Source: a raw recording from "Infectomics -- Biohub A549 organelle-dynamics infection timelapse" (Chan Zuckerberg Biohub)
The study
The archive films live A549 human lung adenocarcinoma cells carrying fluorescent reporters on a combined label-free and light-sheet microscope, to follow organelles and other cell structures with or without Zika or dengue virus. With this marker, 9 uninfected fields (well A1) and 45 dengue fields (MOI 5, five wells) were recorded.

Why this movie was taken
It is one of the uninfected control fields from well A1, with no virus or vehicle added, for comparison with the dengue wells. It was not chosen for any event and may be uneventful. Left: fluorescence, green = G3BP1 (cytosolic; gathers in stress granules), magenta = pAL40 (viral infection reporter). From general knowledge, not the record, such sensors are anchored in the endoplasmic reticulum and move into the nucleus once cut by the viral protease. Right: label-free phase of the same field, one plane. 67 frames, 30 min apart, 5 to 38 h after the other wells were infected (taking the archive's time as the first frame); 0.227 µm per pixel. Fluorescence is a projection that may miss part of the cell depth, at gamma 0.7 and fixed contrast; bright parts can saturate. Bleaching, drift and focus are uncorrected. Fields of this well may overlap.

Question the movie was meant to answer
Without virus, how do the distributions of G3BP1 and the infection reporter, and the cells' shape, movement, division and survival, behave over about 33 h?

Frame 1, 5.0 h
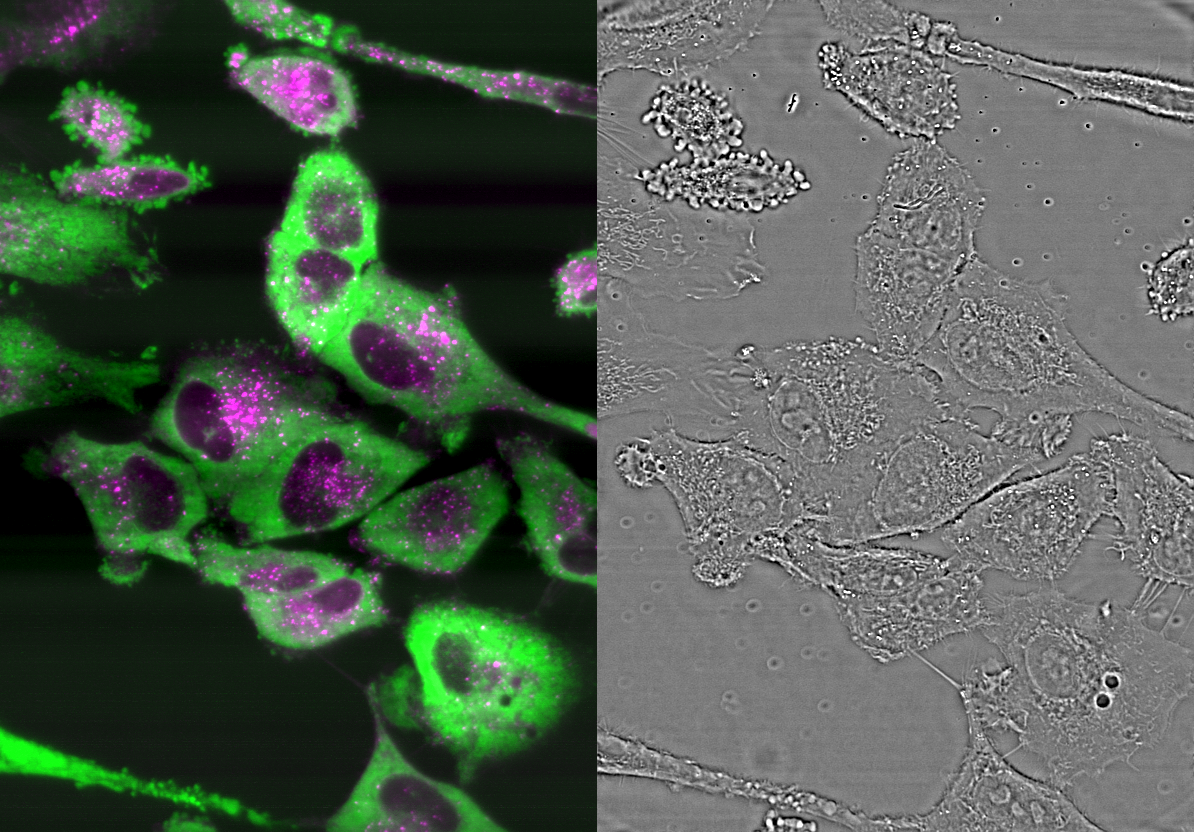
These are A549 lung epithelial cells, and two reporters report on separate parts of their physiology. G3BP1 is an RNA-binding protein that normally stays dispersed in the cytosol. When stress stalls translation and releases mRNA from polysomes, it condenses with that mRNA into stress granules. The pAL40 sensor probably sits on ER membrane until a viral protease frees it to enter the nucleus. With no virus in this well, the field tests how much both signals and the cells themselves change on their own.

At 5 h the cells look largely unstressed. G3BP1 fills the cytoplasm smoothly and is mostly excluded from the nuclei, with no clear stress granules; its brightness differs between cells, probably through unequal expression. pAL40 leaves most nuclei dim and gathers in puncta, often beside the nucleus. That is more punctate than a plain ER network, so some of it may be in lysosomes or aggregates, and nuclear entry is the change to watch for.

Most cells are spread and touch neighbours, some through long, thin processes. A few compact cells are covered in G3BP1-filled blebs, including two lying together, one with a clear intact nucleus. They could be respreading after division, moving by blebbing, or stressed; later frames should help distinguish these.

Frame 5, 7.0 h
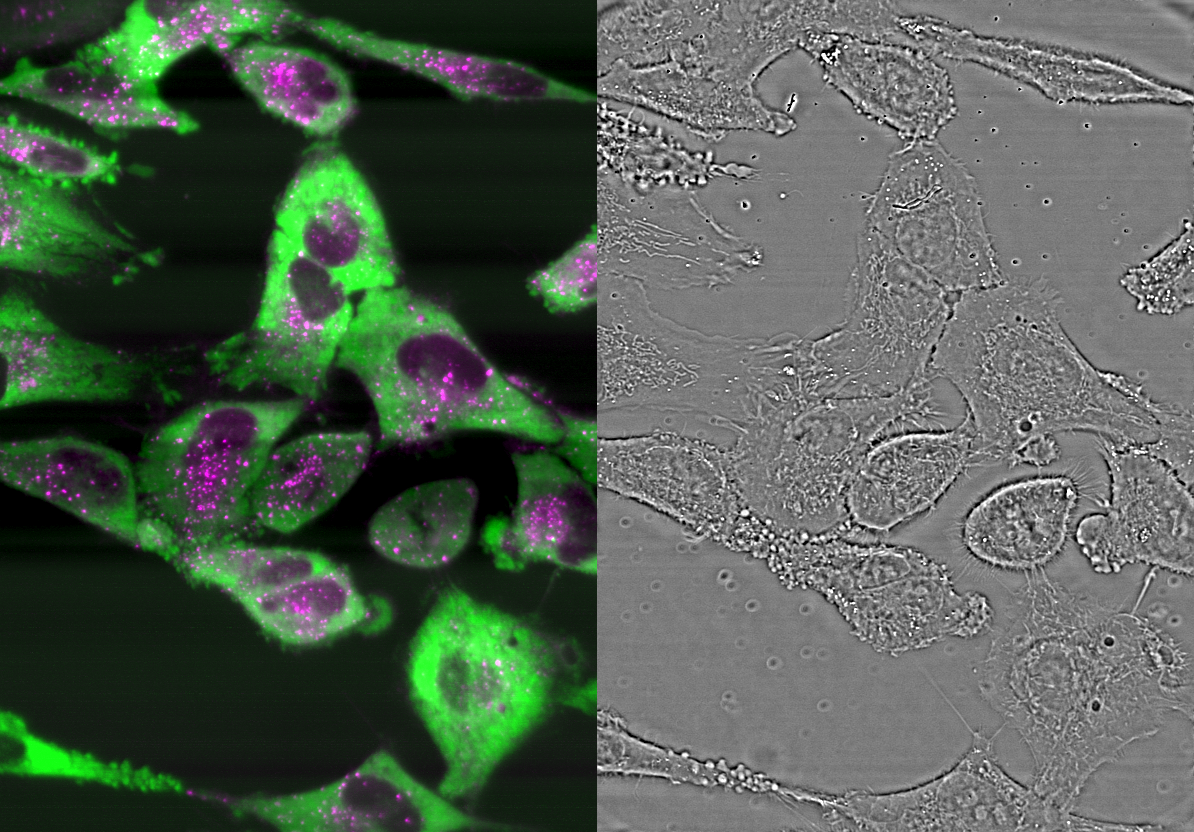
One cell in the central group has entered mitosis. Between 6.5 and 7.0 h it retracts into a compact oval, leaving fine retraction fibres attached to the substrate, and its dark nucleus disappears. G3BP1 now fills nearly the whole cell around an irregular central dark zone, probably condensed chromosomes that exclude it. This fits prometaphase or metaphase: nuclear envelope breakdown mixes cytosol with nuclear contents, while cortical tension rounds the cell and gives the spindle room. Its neighbour contracts too, but a nuclear region still seems discernible, so it may be preparing to divide or simply retracting.

One of the two paired blebbing cells loses its blebs and spreads by 6.5 h, while its partner stays blebbed. Its recovery argues against apoptosis in that cell and fits post-mitotic respreading or a reversible motile state; no division was seen.

G3BP1 forms no clear stress granules, and pAL40 stays mainly outside intact nuclei. Any pAL40 in the mitotic cell's former nuclear space would not by itself indicate cleavage.

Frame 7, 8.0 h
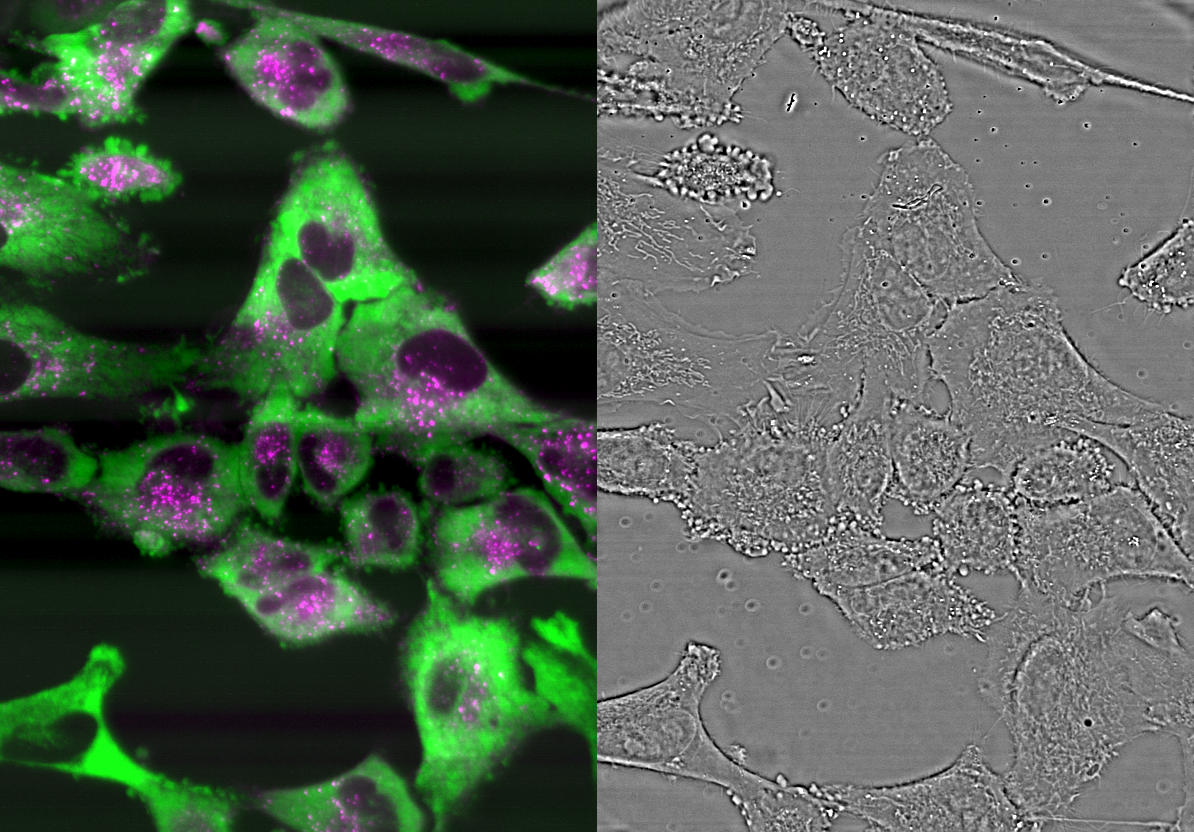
Two neighbouring cells complete division within this hour. By 7.5 h the mitotic cell has been replaced by two small rounded daughters, and the neighbour beside it by another two, with vigorous surface blebbing. That neighbour was therefore preparing to divide at 7.0 h, not simply retracting. The blebs fit late cytokinesis, when cortical contractility squeezes cytoplasm outward and local membrane bulges relieve the pressure.

By 8.0 h all four daughters are respreading, their margins still blebbed, and each has a dark nucleus that excludes G3BP1. Nuclear envelopes have therefore probably resealed and nucleocytoplasmic sorting resumed. pAL40 puncta are inherited by the daughters and, in the neighbour's pair, cluster beside the nuclei, as organelles gathered near the centrosome would.

These blebbed daughters support post-mitotic respreading as one source of blebbing in this field. The compact blebbed cell in the upper group instead advances into open space without dividing, so motility or stress remains possible there. No clear stress granules appear, even through mitosis.

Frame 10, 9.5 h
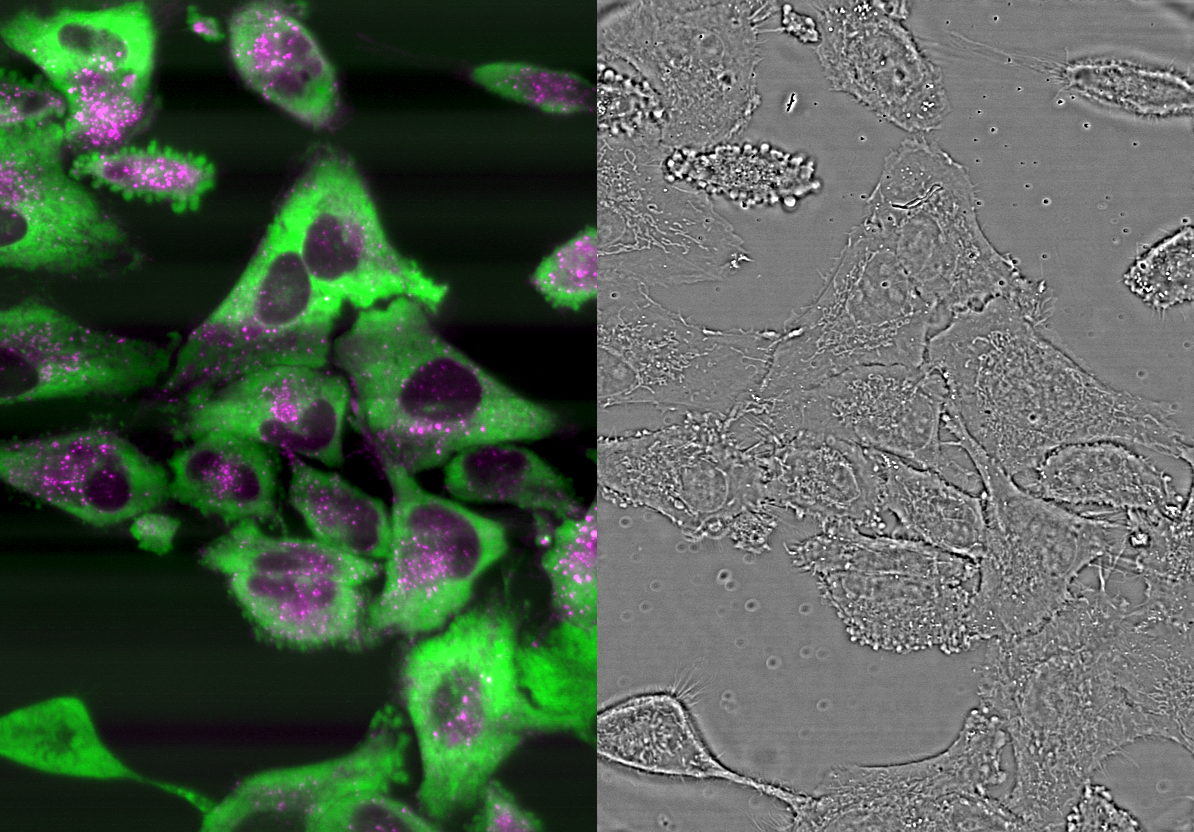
The four daughters are moving from cytokinesis into interphase, flattening and drawing apart as substrate adhesions reform. In the neighbour's pair, both nuclei become kidney-shaped around a cluster of pAL40 puncta, as if organelles gathered near the centrosome indent them. One daughter broadens beneath the upper cells while its sister shifts away. In the other pair, one spreads against the group's edge and the other elongates.

The bright cell at the lower left edge is probably entering mitosis. It keeps a spread body and dark nucleus through 9.0 h. By 9.5 h it has become a compact teardrop with retraction fibres and a thin tether, and G3BP1 fills the former nuclear space except for a faint, irregular zone, probably chromosomes.

A central-left cell migrates outward and leaves a G3BP1-containing cytoplasmic fragment behind. The upper blebbed cell advances again, favouring motility over death. No clear stress granules form, and interphase nuclei still largely exclude pAL40.

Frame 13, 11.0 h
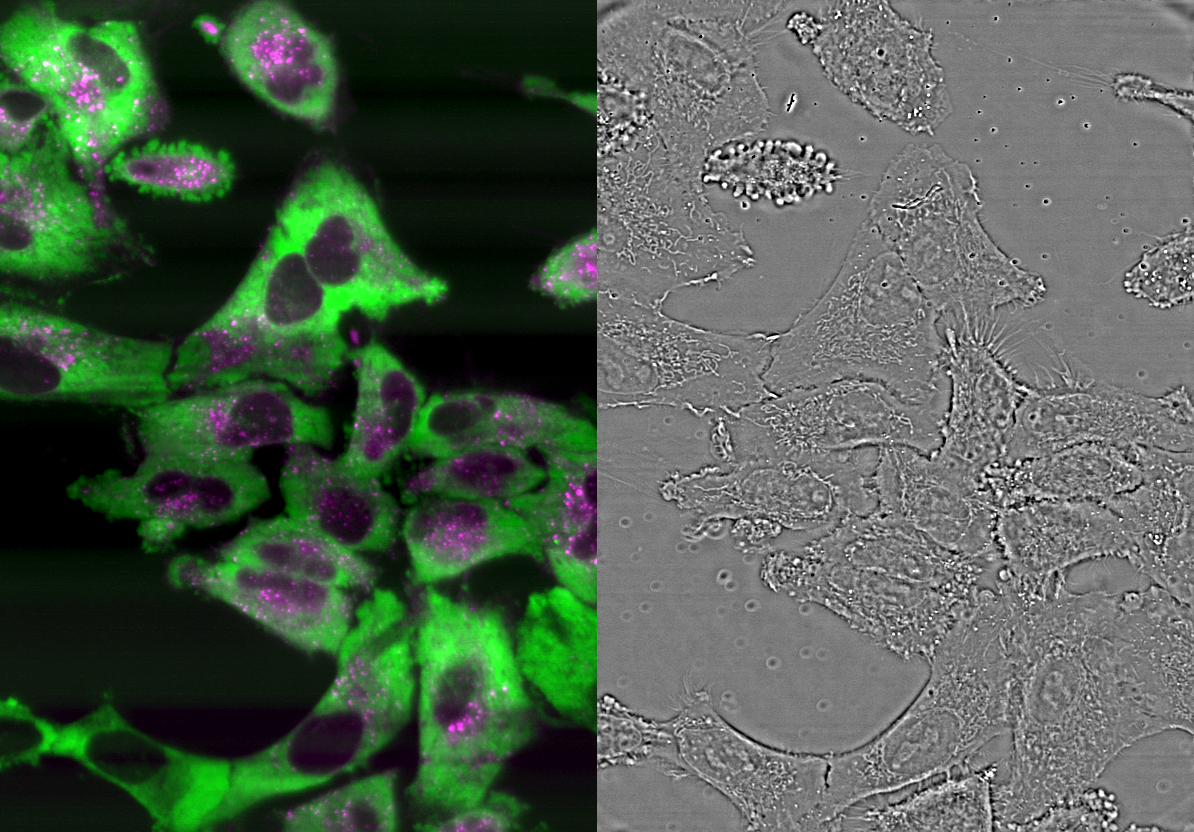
The large, flat cell right of centre passes through most of mitosis in about an hour. Between 9.5 and 10.0 h it retracts into a spindle shape on retraction fibres, and its nucleus gives way to an oblique bar that excludes G3BP1, almost certainly the metaphase plate. The bar lies across the cell's long axis, and by 10.5 h two daughters have separated roughly along that axis, as expected when cell shape orients the spindle. Both already have G3BP1-excluding nuclei and inherited pAL40 puncta, and they flatten by 11.0 h.

The lower-left teardrop was indeed mitotic: two daughters appear by 10.0 h and spread, still connected by a narrow G3BP1-filled link, either a midbody bridge or simple contact.

Below the central mitosis, a cell withdraws a long pAL40-containing process and shifts right; a small pAL40-positive remnant remains in the gap. The upper blebbed cell keeps advancing.

Pale spots in the top-left cell coincide with pAL40 puncta, so overlap is likelier than stress granules. pAL40 does not fill interphase nuclei.

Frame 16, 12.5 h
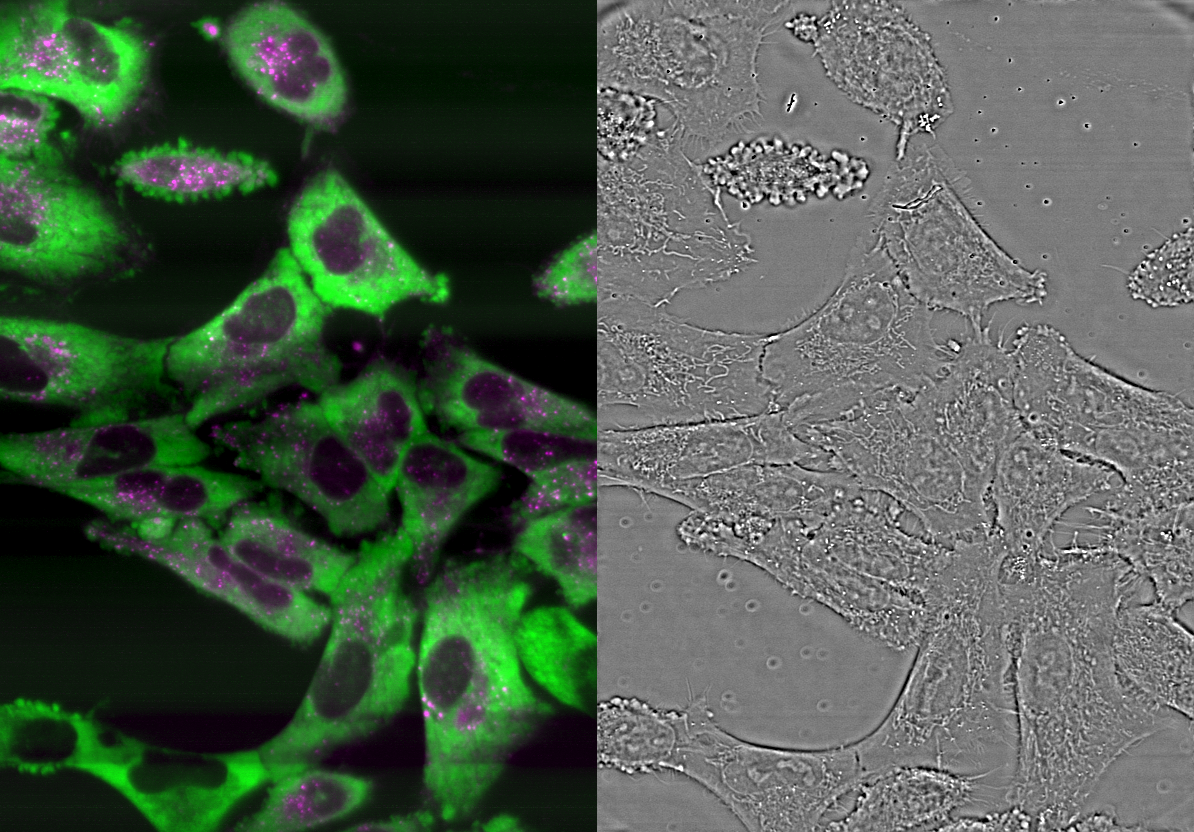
The cells spend this interval rearranging and spreading, with cycles of adhesion and contraction changing who touches whom. The two upper central cells, whose bodies overlapped closely, peel apart by 11.5 h and leave a thin gap, confirming two cells rather than one binucleate cell. In the central group, one cell moves away to the right while a neighbour slips inward and becomes triangular with a trailing process. Two cells on the left side of the group elongate outward, their nuclei moving with them, as in directed migration into free space.

A cell at the lower edge enters mitosis. By 11.5 h it is a smooth sphere about 18 µm across on retraction fibres, its dark nucleus gone and G3BP1 throughout except for a faint central bar, probably chromosomes. At 12.0 h a smaller rounded cell carries a smooth G3BP1-filled lobe without a nucleus, and by 12.5 h it has flattened around a reformed nucleus with a central G3BP1 spot. Only one daughter is seen, so the frame edge probably hides the other, though exit without division cannot be excluded.

The upper blebbed cell stretches yet survives, further weakening an apoptotic reading. G3BP1 stays diffuse, and pAL40 remains punctate, with no nuclear filling; puncta over some nuclei may simply be superimposed by projection.

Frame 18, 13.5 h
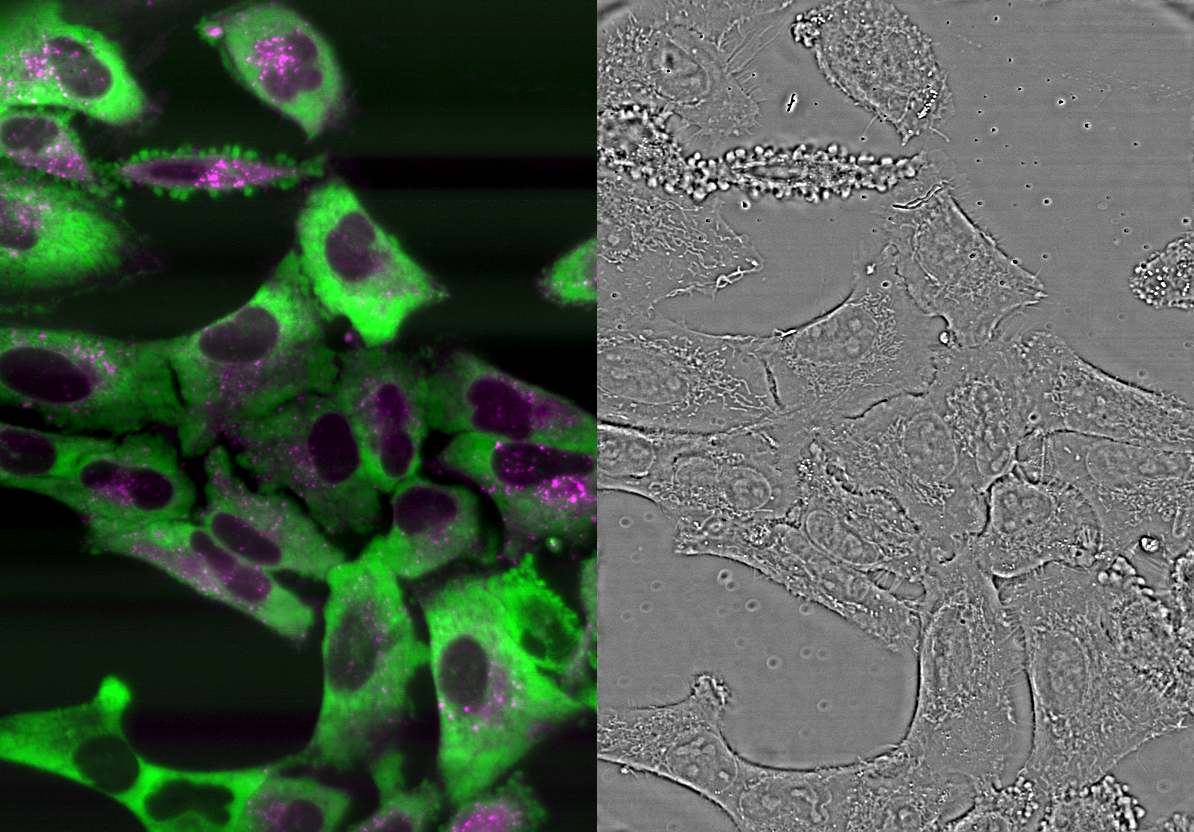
The cells keep turning over and rearranging, with no sign that either reporter is responding to stress. At the lower right, a bright cell rounds sharply by 13.0 h; by 13.5 h a blebbed cell with a G3BP1-excluding nucleus lies there, with more blebbed material beside it. This fits mitosis followed by early respreading, but the frame edge hides whether two daughters formed.

In the central group, the triangular cell withdraws its trailing process and becomes compact, as when rear adhesions release and contractility pulls the tail in. To its left, two cells whose nuclei lay closely side by side begin to part, and one extends into the gap above. The blebbed cell at the lower left edge spreads and sends up a process with a blebbed tip.

The upper blebbed cell stretches into a narrow spindle with a visible elongated nucleus, evidence that its blebbing is compatible with survival. G3BP1 remains diffuse; pAL40 puncta overlie several nuclei at the right, without clear nuclear filling.

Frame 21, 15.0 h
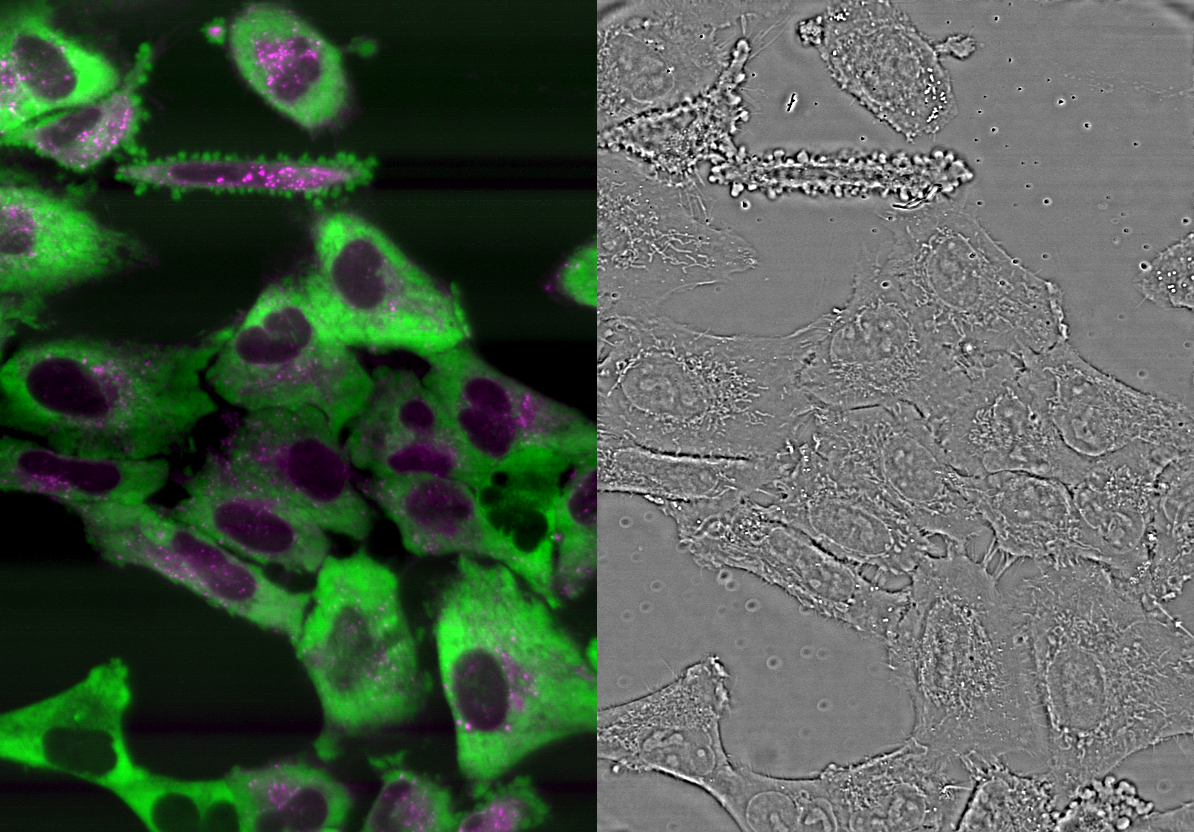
The most striking change is in nuclear shape. The bright blebbed cell at the lower right smooths out by 14.0 h and wedges upward among its neighbours. By 14.5 h its G3BP1-excluding region is deeply lobed, and by 15.0 h it is several lobes with a small separate body. If it came from the earlier rounding, a faulty mitosis that left a multilobed nucleus is possible; squeezing or vacuoles could also produce this pattern.

In the central group, a dumbbell-shaped nucleus bends, then appears as two unequal bodies without the cell rounding. This is therefore not ordinary mitosis, and a thin connection may remain. The lower of the two upper central cells also develops a deeply cleft nucleus, while the upper one keeps an oval, probably because cytoskeletal forces or organelles indent the first.

At the upper left, a blebbed cell smooths by 14.5 h and blebs again by 15.0 h, showing that blebbing is reversible. The spindle-shaped cell keeps advancing.

G3BP1 forms no clear stress granules, and pAL40 does not fill nuclei, so abnormal nuclear shapes here arise without added virus.

